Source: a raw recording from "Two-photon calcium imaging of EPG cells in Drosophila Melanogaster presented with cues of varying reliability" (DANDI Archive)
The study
The authors image EPG (head-direction, or compass) neurons in Drosophila walking on a ball with a visual stripe and/or wind as cues, and ask how cue reliability shapes the head-direction signal and how cues are combined and learned.

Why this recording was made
It is one of many, from a final stripe-only closed-loop block (the stripe moves with the fly's own turns) after a block pairing stripe and wind. Head-fixed adult female, fly 34, 60D05/GCaMP7f; GCaMP7f brightens with calcium. The protocerebral bridge runs across the frame; each half maps the full circle of directions. Top: fluorescence, mean of 12 planes. Bottom: rise above each pixel's 20th percentile, where leftover brain movement also shows. 183 frames, 0 to 59.49 s, about 0.33 s apart, each averaging 3 volumes; motion-corrected, smoothed, rotated 90 degrees, possibly mirrored; scale not recorded. The excerpt had the most turning of three random stretches. Recorded heading (every 1.5 s, cumulative degrees) is nearly constant around 7.5-12, 24-30, 36-40.5 and 55.5-58.5 s, with large changes around 13.5-15, 34.5-36 and 45-46.5 s.

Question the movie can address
How is calcium activity distributed along the bridge over time, and does it relate to the fly's turning?

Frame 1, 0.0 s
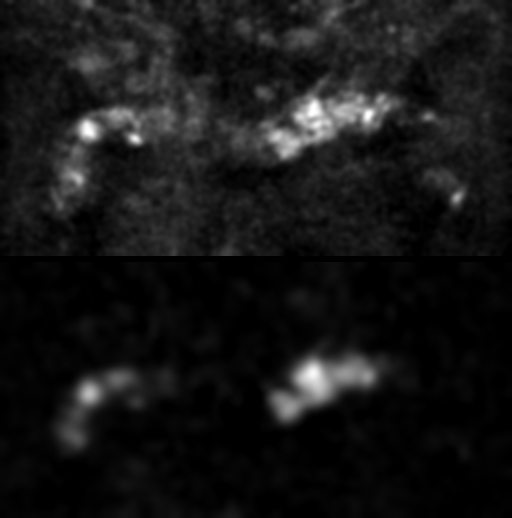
The bridge holds one compass bump in each half, the normal signature of a ring attractor representing a single heading. EPG neurons have dendrites in the ellipsoid body, where their wedges tile a ring, and each sends an axon to one glomerulus of the bridge. From other work, local excitation and broad inhibition, partly through Delta7 neurons in the bridge, keep one group of neighbouring EPG cells active. Turning signals from PEN neurons push that group around the ring, while ring-neuron input carrying the stripe's position anchors it. Because each half of the bridge repeats the full circle, the two bumps should shift along it together, in the same direction, about one half-bridge apart.

Here GCaMP7f reports raised calcium in the lateral and middle glomeruli of one half and in the medial to middle glomeruli of the other, as that repeated map predicts. The second bump is stronger, perhaps through uneven expression or sampling. The far lateral tip of that half glows in raw fluorescence but barely rises above its baseline, so those axons are visible but probably near rest. One frame cannot give heading, since the bump's offset from the stripe varies between flies; the test is whether both bumps travel when this fly turns.

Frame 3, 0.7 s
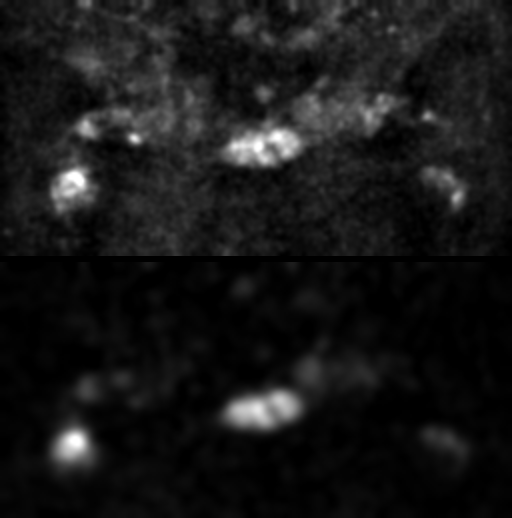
The compass bump has rotated, and it did so as the repeated map predicts. In one half of the bridge EPG activity moves outward to the lateral tip, while in the other it moves inward to the midline, so both bumps travel the same way along the bridge. By 0.3 s the new glomeruli already outshine the old ones. By 0.7 s the old ones hold only a faint remnant, probably slow GCaMP7f decay. Resting landmarks stay put, which argues against brain movement.

The once-quiet lateral tip of the second half now rises weakly, and the midline patch seems to reach into the first half's medial glomerulus. That fits a bump crossing the map's seam, where each half's medial and lateral ends represent neighbouring directions.

Recorded heading increases by 62 degrees between 0 and 1.5 s, about the one to two glomeruli that the bump moves, so this is the compass following a turn, probably through PEN neurons. It also sets the sign: increasing heading goes with movement toward the first half's lateral tip. The first half's tip now matches the midline in brightness, so the earlier inequality was not fixed.

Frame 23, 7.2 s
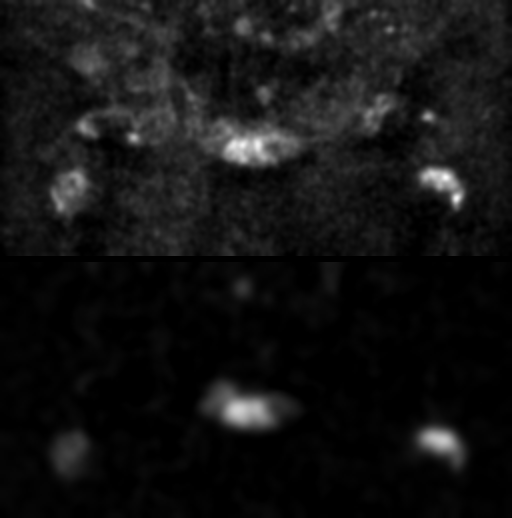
The compass bump holds one heading for a few seconds, drifts slightly back, then swings the other way across the map's seam. Until about 3 s EPG activity stays in the first half's lateral tip and at the midline, while the second half's weak lateral rise fades. From about 3.9 to 6.2 s both bumps creep together: the midline activity leans into the second half as the first half's lateral activity extends inward, reversing the earlier direction.

Between 6.2 and 7.2 s the first half's tip dims, the midline peak moves into that half's medial glomeruli, and the second half's lateral tip lights up. This is one rotation, with each half's bump leaving one end and re-entering at the other. The dim old tip could be the bump's flank or decaying GCaMP7f.

Both movements match the fly's turns in direction. Heading falls from 50 degrees at 3 s to 2 at 4.5 s, opposite to the first turn, then rises to 33 at 6 s and 90 at 7.5 s. The creep is much smaller than the 48-degree backward turn, so the compass underfollowed it, perhaps held by stripe input; the swing follows the later turn, probably through PEN drive. Heading is constant at 90 degrees from 7.5 s, so the bump should now hold.

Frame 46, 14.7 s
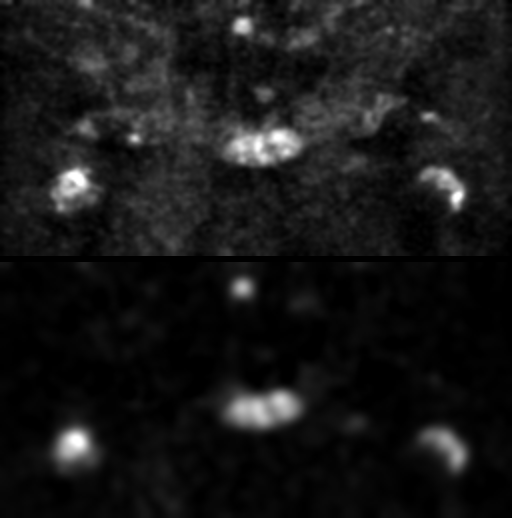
The compass bump does not hold as predicted: it drifts back across the map's seam by about one glomerulus while recorded heading stays at 90 degrees from 7.5 to 12 s. From about 8.5 to 11.1 s EPG activity spreads from the first half's medial glomeruli into the second half's, the first half's tip rises, and the second half's tip fades. It then stays put, fairly dim, to 12.1 s. This takes too long to be only GCaMP7f decay, so the ring attractor probably relaxed toward another position, perhaps pulled by stripe input. The dimness fits other work in which EPG bump amplitude falls at low turning speed (PMC5440168, PMC9729112).

By 13.4 s the bump has swung the opposite way, strongly activating the second half's tip, as heading rises to 137 degrees at 13.5 s. By 14.7 s the first half's tip and both sides of the midline are bright again, as heading falls to 2 degrees at 15 s. The bump therefore went out across the seam and came back, following a turn and a larger counter-turn that probably reversed PEN drive, rather than making a full rotation. The lingering second-half tip may be calcium decay or a broad bump straddling the seam.

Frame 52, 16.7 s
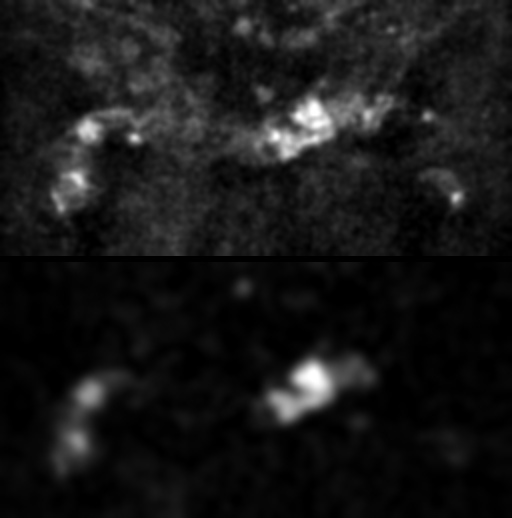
The compass bump rotates away from the map's seam in steps, and its two copies stay linked. By 15.0 s EPG activity has recruited the next glomerulus outward from the midline in the second half, while that half's lateral tip has dimmed sharply. From 15.4 to 16.3 s the bump mostly holds, with the newly recruited glomerulus dipping briefly at 16.0 s. Between 16.3 and 16.7 s it jumps on: that glomerulus becomes the peak, its outer neighbour begins to rise, and in the first half activity spreads from the fading tip to the next glomeruli inward.

The second half's tip keeps fading to near baseline, so its glow at 14.7 s was probably the bump's flank plus slow GCaMP7f decay, not a separate bump.

The direction fits the turn, because heading falls from 137 degrees at 13.5 s to 2 at 15 s and to -47 at 16.5 s. The hold does not: heading changes by another 49 degrees while the bump stays almost still, so the compass falls behind and the jump at 16.7 s looks like part of a delayed catch-up. Stripe input holding the bump, or weak PEN drive in a gradual turn, could cause such a delay.

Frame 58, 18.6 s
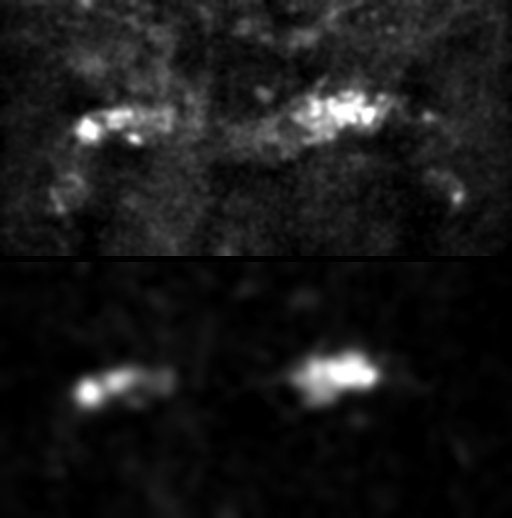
The compass bump backtracks toward the map's seam, then rotates past its earlier position, so the jump at 16.7 s was not a settled move. At 17.0 s EPG activity still edges outward from the midline in the second half. By 17.7 s the peak has slipped back to the glomerulus nearer the midline, and the first half's lateral tip has brightened with it. The two copies reverse together, which argues for movement of one ring bump rather than noise in single axons.

From 18.0 to 18.6 s the bump swings quickly the other way. EPG axons in the middle of both halves become most active, while the first half's tip and the midline fall close to baseline. That fall takes only about 0.6 s, so the second half's longer glow after 14.7 s was probably weak bump-flank activity more than slow GCaMP7f decay.

Recorded heading only falls, from -47 degrees at 16.5 s to -68 at 18 s, so the samples show no counter-turn to explain the backtrack. A brief one between samples is possible, but the ring attractor may instead have been pulled back toward its earlier position. The swing goes in the direction of the turn and comes as heading reaches its lowest value, so the bump is probably catching up late.

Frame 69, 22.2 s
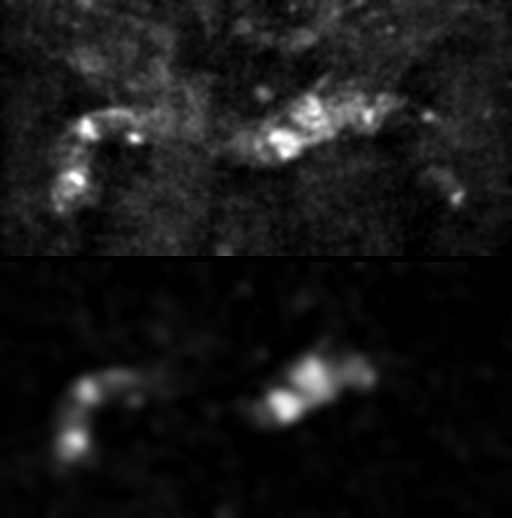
The compass bump turns back toward the map's seam, undoing the swing of 18.6 s in two quick steps with a hold between them. EPG activity stays in the middle glomeruli until 19.3 s. By 19.9 s the second half's peak has moved one step toward the midline, while the first half loses its most medial activity and faintly recruits axons toward its lateral tip. Both copies then mostly hold until 21.6 s, with the second half's outer flank only wavering.

By 22.2 s a new medial glomerulus rivals its dimming neighbour in the second half, and the first half's tip lights up. The bump now straddles neighbouring glomeruli in each half. From other work, one glomerulus spans about 45 degrees, so smooth rotation can look stepwise here.

The two steps probably differ in cause. Heading is -61 degrees at both 19.5 and 21 s, so the first step has no matching turn in the samples and may be a small drift or stripe correction. The second comes as heading rises from -61 to 4 degrees at 22.5 s, which fits PEN drive during a turn. Heading is nearly constant from 24 s, which will test whether the bump now holds.

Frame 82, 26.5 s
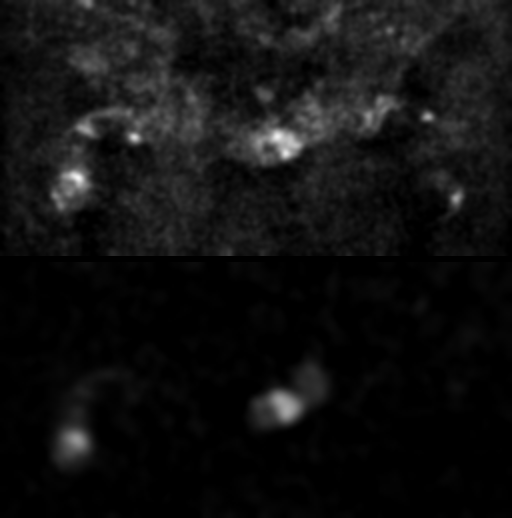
The compass bump completes its step toward the map's seam and then holds there, as predicted for a fly that is barely turning. Little moves until 22.9 s. By 23.5 s the second half's outer active glomeruli have dropped sharply, its most medial one dominates, and activity reaches across the midline into the first half. The first half's inward axons fade together, leaving its lateral tip, so both copies make the same step. The outer neighbour partly rebounds at 24.2 s and fades by 25.2 s, a brief wobble.

From 25.2 to 26.5 s the peaks stay on the same EPG axons while recorded heading is nearly constant, unlike the drift around 8.5 to 11.1 s. Recurrent excitation and stripe input probably hold the bump in place. It becomes narrower and dimmer, probably because PEN drive falls with less turning, although lower arousal or slower walking could also contribute. The faint outer-flank rise at 26.5 s is too small to call renewed rotation.

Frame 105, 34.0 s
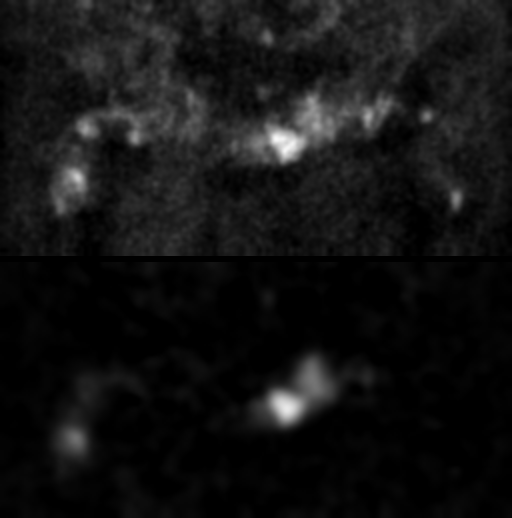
The compass bump holds one position for as long as the fly's heading is steady, then brightens and starts moving again. From 26.5 to 30.1 s the same EPG axons stay active at the first half's lateral tip and beside the midline. The weak outer flank wavers, and at 28.1 s the peaks dip briefly while a far medial glomerulus of the first half flickers on in a single frame. With heading between 18 and 22 degrees, this is the clearest match so far between a still fly and a stable, dim bump.

Brightening begins at 30.4 s. By 31.4 s both copies are much brighter, and midline activity leans into the first half as the outer flank disappears, a small shift toward the seam. By 32.7 s the bump has swung the other way: the second half's next glomeruli outward dominate, while the first half's tip gives way to axons further inward. From 33.0 s both copies move partly back and stay there to 34.0 s.

Heading falls from 22 degrees at 30 s to 5 at 31.5 s and -13 at 33 s. The swing at 32.7 s fits this turn, but the lean before it and the return after it go the opposite way. Short counter-turns between samples or stripe correction could explain them. Renewed turning, and perhaps arousal, probably brightens the bump.

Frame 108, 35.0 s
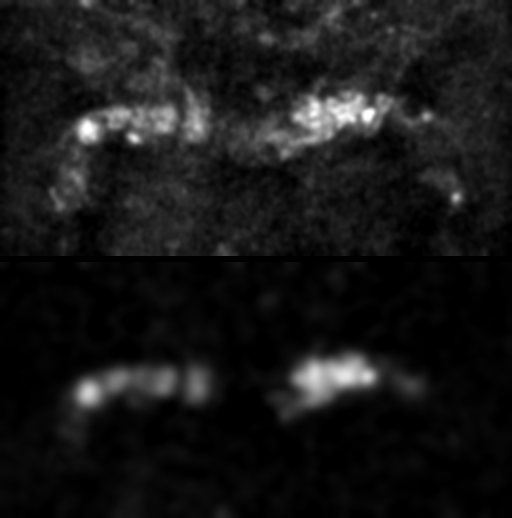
The compass bump rotates away from the map's seam, slowly at first and then very fast, in step with a turn that speeds up: heading goes from -13 degrees at 33 s to -52 at 34.5 s and -163 at 36 s. From 34.0 to 34.6 s EPG activity shifts by about one glomerulus: beside the midline the old peak dims as its outer neighbour overtakes it, and in the first half the lateral tip gives way to axons just inward.

By 35.0 s both copies have jumped on together. The second half's middle glomeruli are now strongest, the midline holds only a remnant, and the first half is active from its bend almost to its medial end. Turn-driven PEN input probably pushes the ring bump here, and the bright signal fits added drive.

The bump looks unusually wide, probably because averaging three volumes and slow GCaMP7f decay blur a fast sweep, although a truly broader bump is possible. If it is blur, the bump should narrow when heading steadies from 36 s.

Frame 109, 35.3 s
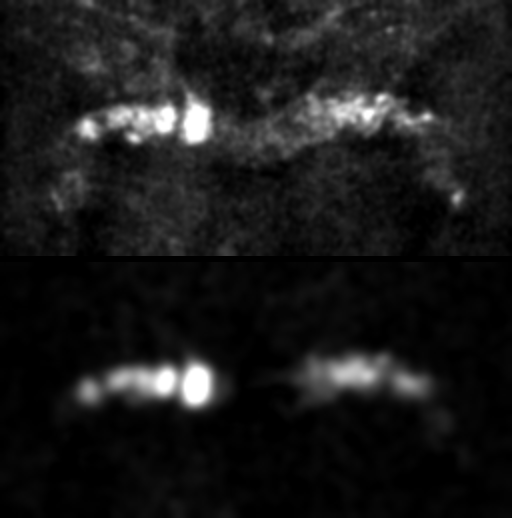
The compass bump keeps rotating the same way, toward the first half's medial end and the second half's lateral side. In the first half, EPG axons in the two most medial active glomeruli brighten sharply and become the peak, while those at the bend dim. In the second half the medial flank fades, the middle axons weaken but remain strongest, and the next glomerulus outward rises, with a faint trace toward the lateral tip. Recorded heading changes greatly over 34.5 to 36 s, so continuing PEN drive during a turn is the likely cause.

Each half still shows a leading rise and a fading trail, which supports the idea that a fast sweep plus slow GCaMP7f decay widens the bump. The first half is now clearly brighter, so the imbalance depends on bump position or turning. Uneven expression or sampling between glomeruli could explain this, as could turn-related asymmetry between halves. Further rotation this way would bring the bump back to the map's seam.

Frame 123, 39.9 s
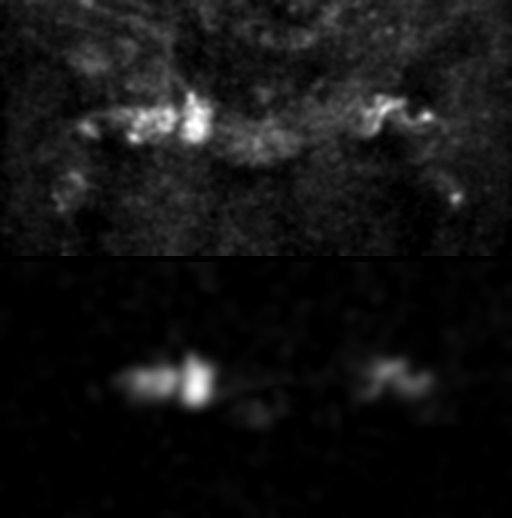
The compass bump stops short of the map's seam and holds, as predicted for steady heading: the fly stays at -163 degrees from 36 s. By 36.0 s the bump's trailing side has collapsed: EPG axons at the first half's bend dim, and the second half's medial to middle axons fade, leaving its outer glomeruli strongest. The bump therefore narrows as the turn ends, supporting the idea that a fast sweep and GCaMP7f decay widened it.

Both copies then keep their positions to 39.9 s. This differs from the 25 to 30 s hold near the seam, so the ring attractor can hold more than one heading, probably with help from stripe input.

The bump fades while it holds. The first half's peak is too bright for the display to show a slow decline, but its neighbour loses about a quarter of its rise between 36.0 and 39.6 s, and by 39.9 s both halves drop further. This is far slower than GCaMP7f decay, so drive to EPG neurons probably runs down gradually after the turn, as in the earlier hold; continued walking or arousal may slow it. A faint rise near the midline at 39.9 s could begin a shift, but is too weak to call one.

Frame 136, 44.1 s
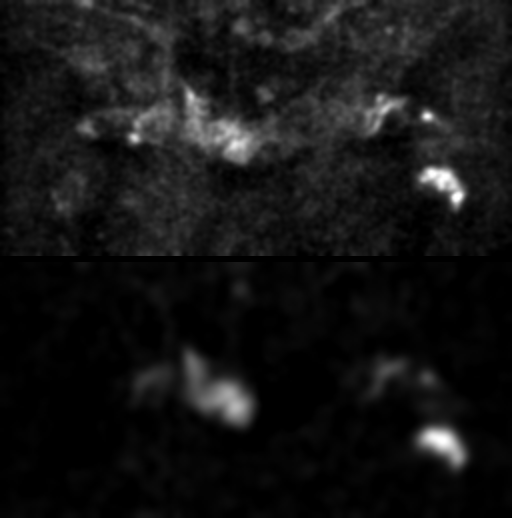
The compass bump holds its position until about 42.8 s, then rotates to the map's seam, continuing in the direction of the 34.5 to 36 s turn. Its amplitude fluctuates first: the same EPG axons dim by 40.2 to 40.5 s, recover at 41.2 s and dim again at 41.8 s. At the first dip a weak second patch appears in both halves, beside the midline and at the first half's lateral tip, roughly half a turn away from the main bump and near its 25 to 30 s position; a fainter one returns at 41.8 s. The surrounding tissue does not shift or change, so brain movement is an unlikely cause. Inhibition from a weakened bump probably loosened, letting a rival ring position flicker on.

By 42.5 to 42.8 s both copies brighten in place, and at 43.5 s activity just begins spilling to the next glomeruli. By 44.1 s the first half's peak lies beside the midline and the second half's lateral tip is strongly active, with weak trails behind. Heading moves from -158 degrees at 42 s to -197 at 43.5 s, so this is a turn of about one glomerulus. Brightening precedes visible rotation here, perhaps because walking or arousal raises drive before PEN input shifts the bump.

The second half's tip is now as bright as the first half's peak, again fitting glomerulus-specific expression or sampling.

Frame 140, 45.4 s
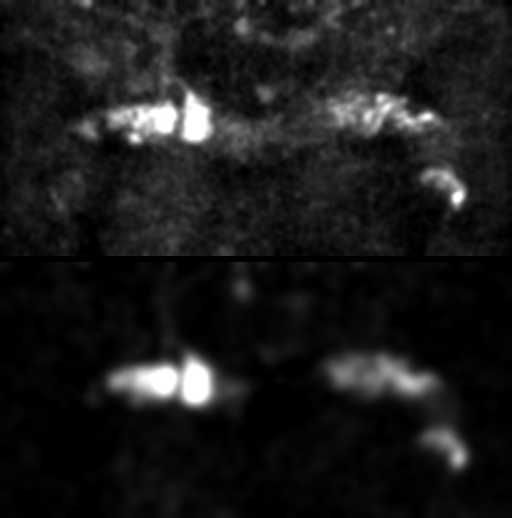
The compass bump settles briefly at the map's seam, then reverses and rotates back as the large heading change begins at 45 s. Until 44.8 s the peaks stay on the first half's medial glomerulus and the second half's lateral tip while the trailing flanks fade, so the step at 44.1 s was complete. At 45.1 s EPG activity spreads outward in the first half and begins to rise in the second half's middle glomeruli. By 45.4 s the first half's middle glomeruli are intensely active and its medial peak has nearly gone; the second half's tip has dimmed, perhaps leaving a decaying GCaMP7f trail.

Heading rises from -197 degrees at 43.5 s to -165 at 45 s and keeps rising, opposite in sign to the 34.5 to 36 s turn, so the bump reverses because the fly reversed, probably with opposite PEN drive. Brightening accompanies movement here rather than preceding it, so that earlier order is not general. The first half again dominates near this position despite opposite rotation, favouring glomerulus-specific expression or sampling over turn-direction asymmetry.

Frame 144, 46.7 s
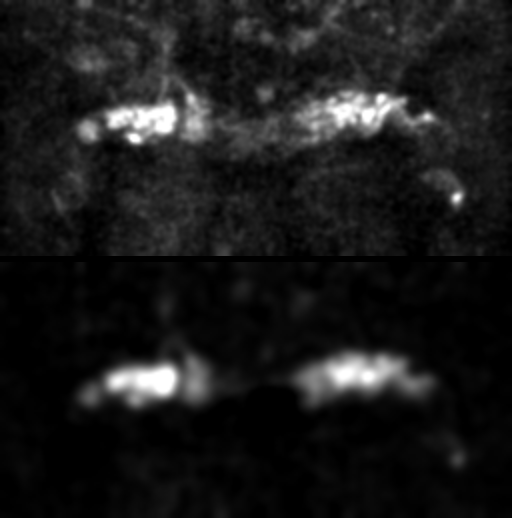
The compass bump keeps rotating away from the map's seam, in the direction set by the reversal at 45.1 s, but more slowly than the fly turns. From 45.4 to 46.1 s the peak EPG axons in both halves barely move while the second half's lateral tip fades almost to baseline, so its glow was a decaying trail, as suspected.

Between 46.1 and 46.7 s both copies move on by about one glomerulus. In the first half the inner of the two bright glomeruli drops sharply, its outer neighbours become the peak, and the glomerulus at the bend begins to rise. In the second half the middle axons brighten and activity spreads toward the midline.

Heading rises by 145 degrees between 45 and 46.5 s, nearly 100 degrees per second, while the bump covers only about two glomeruli, so it now trails the fly. Turn-driven PEN input is the likely push, but it seems unable to move this very bright bump fast enough, perhaps helped by GCaMP7f lag. The second half now nearly matches the first without a reversal in direction, further favouring glomerulus-specific expression or sampling as the source of the imbalance.

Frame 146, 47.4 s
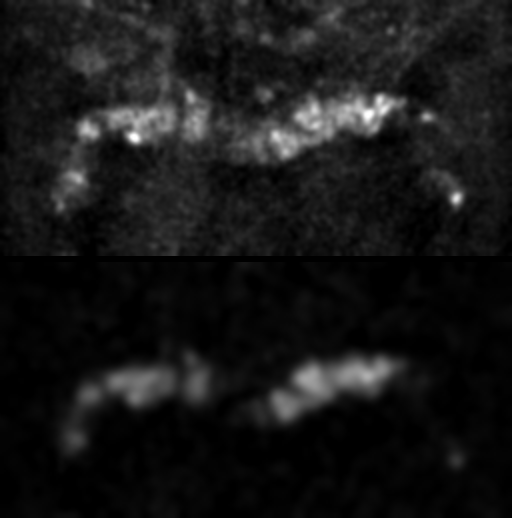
The compass bump keeps rotating toward the first half's lateral side, but it broadens and its peak weakens instead of jumping cleanly. By 47.1 s the EPG axons that led at 46.7 s have dimmed in both halves, most sharply in the first, while activity reaches that half's bend and begins to rise at its lateral tip. In the second half the outer flank fades as activity spreads toward the midline, and by 47.4 s two more medial glomeruli nearly match the middle ones.

Heading goes from -20 degrees at 46.5 s to 27 at 48 s, so the fly is still turning the same way and the trailing bump is catching up. At 35.0 s the bump was wide but bright. Here it is wide with a lower peak, because activity is shared between the old middle axons and the new positions. A sweep blurred by slow GCaMP7f could contribute, but the first half's inner glomerulus hardly fades between 47.1 and 47.4 s, suggesting a truly broader bump. Stripe input marking the new direction while recurrent activity holds the old one could produce this, as could falling drive. If it is blur, the trailing axons should soon go quiet.

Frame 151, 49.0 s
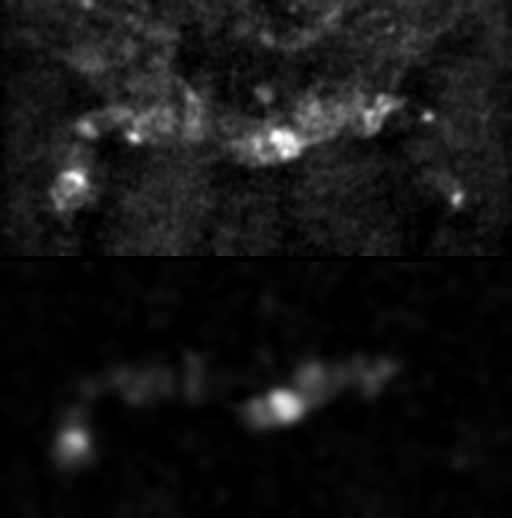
The compass bump completes its step to the first half's lateral tip, then sharpens there as the older EPG axons go quiet. The move is quick: by 47.7 s that tip and the second half's glomerulus near the midline are both bright, and these peaks stay put to 49.0 s. The middle glomeruli of both halves fade more gradually and still glow faintly at the end.

This trail lasts well over a second, and its fading almost stops between 47.7 and 48.7 s, whereas axons fell nearly silent in about 0.6 s at 18.0 to 18.6 s. It is therefore not simple sweep blur; probably some firing persisted there until broad inhibition, perhaps through Delta7 neurons, suppressed it. Slow GCaMP7f decay after the intense activity from 45.4 s could also contribute.

Since 45.1 s the bump has travelled roughly two thirds of the map, ending close to its 25 to 30 s position, on the other side of the seam from where it began. Heading has risen from -197 degrees at 43.5 s to 27 at 48 s and is still rising toward 59 at 49.5 s, a similar fraction of a circle. The compass thus ends the sweep only slightly behind the fly.

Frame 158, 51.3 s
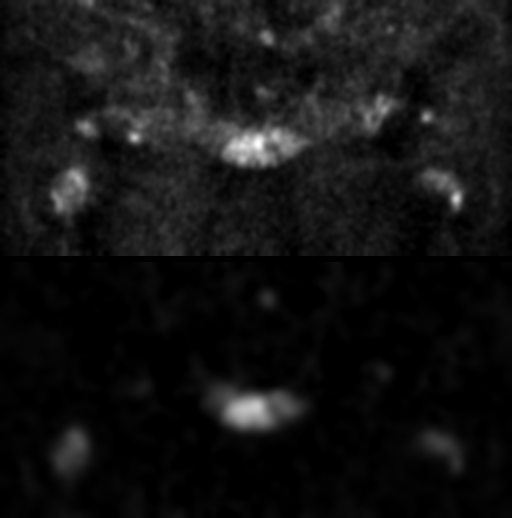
The compass bump settles near the map's seam, then crosses it in the direction it has travelled since 45.1 s. By 49.7 s the trailing EPG axons in the middle of both halves are nearly silent while the first half's lateral tip has brightened, as expected if broad inhibition lets one ring position win. The bump then mostly holds, with a brief backward wobble at 50.7 s, when the second half's outer neighbour brightens.

Between 51.0 and 51.3 s it steps over the seam: the first half's tip dims, the midline peak moves into that half's medial glomerulus, and the second half's lateral tip rises. Activity at both ends of the map suggests the bump still straddles the seam.

This returns it close to its 44.8 s position, a nearly complete circuit. The fly made one too: heading climbs from -197 degrees at 43.5 s to 80 at 51 s and is still rising. The bump holds while heading goes from 59 degrees at 49.5 s to 80, then steps across, so the step probably combines delayed catch-up with renewed PEN drive. Stripe input may contribute.

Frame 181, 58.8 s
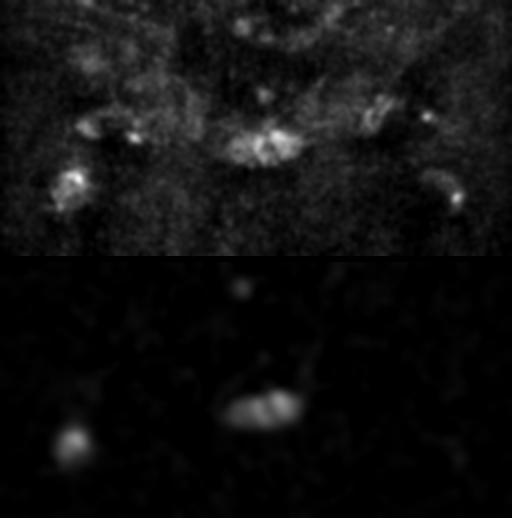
The compass bump finishes crossing the map's seam, reverses, then holds while recorded heading is constant. By 52.6 s EPG axons in the second half's lateral tip are intensely active and the first half's tip is near baseline, so the straddling at 51.3 s was an unfinished step. At 53.9 s the midline peak slides back and the first half's tip faintly returns. By 54.9 s that tip is bright, the second half's tip has largely fallen silent, and activity spans the midline.

Heading peaks at 144 degrees at 52.5 s, falls to 70 at 54 s and stays at 56 from 55.5 s, so the bump follows a turn and counter-turn in order and direction, probably through PEN neurons.

The bump then holds about one glomerulus nearer the seam than at 25 to 30 s, when heading was about 18 degrees. That shift fits the 38-degree difference in heading, so the compass separates these two directions. It dims steadily during the hold, repeating the link between steady heading and a weaker bump. The slight lean into the second half at 58.8 s is too small to call rotation.

A spot joined to the medial bridge by a thin process peaks near 53.9 s and fades slowly; it is probably an EPG cell body and neurite.

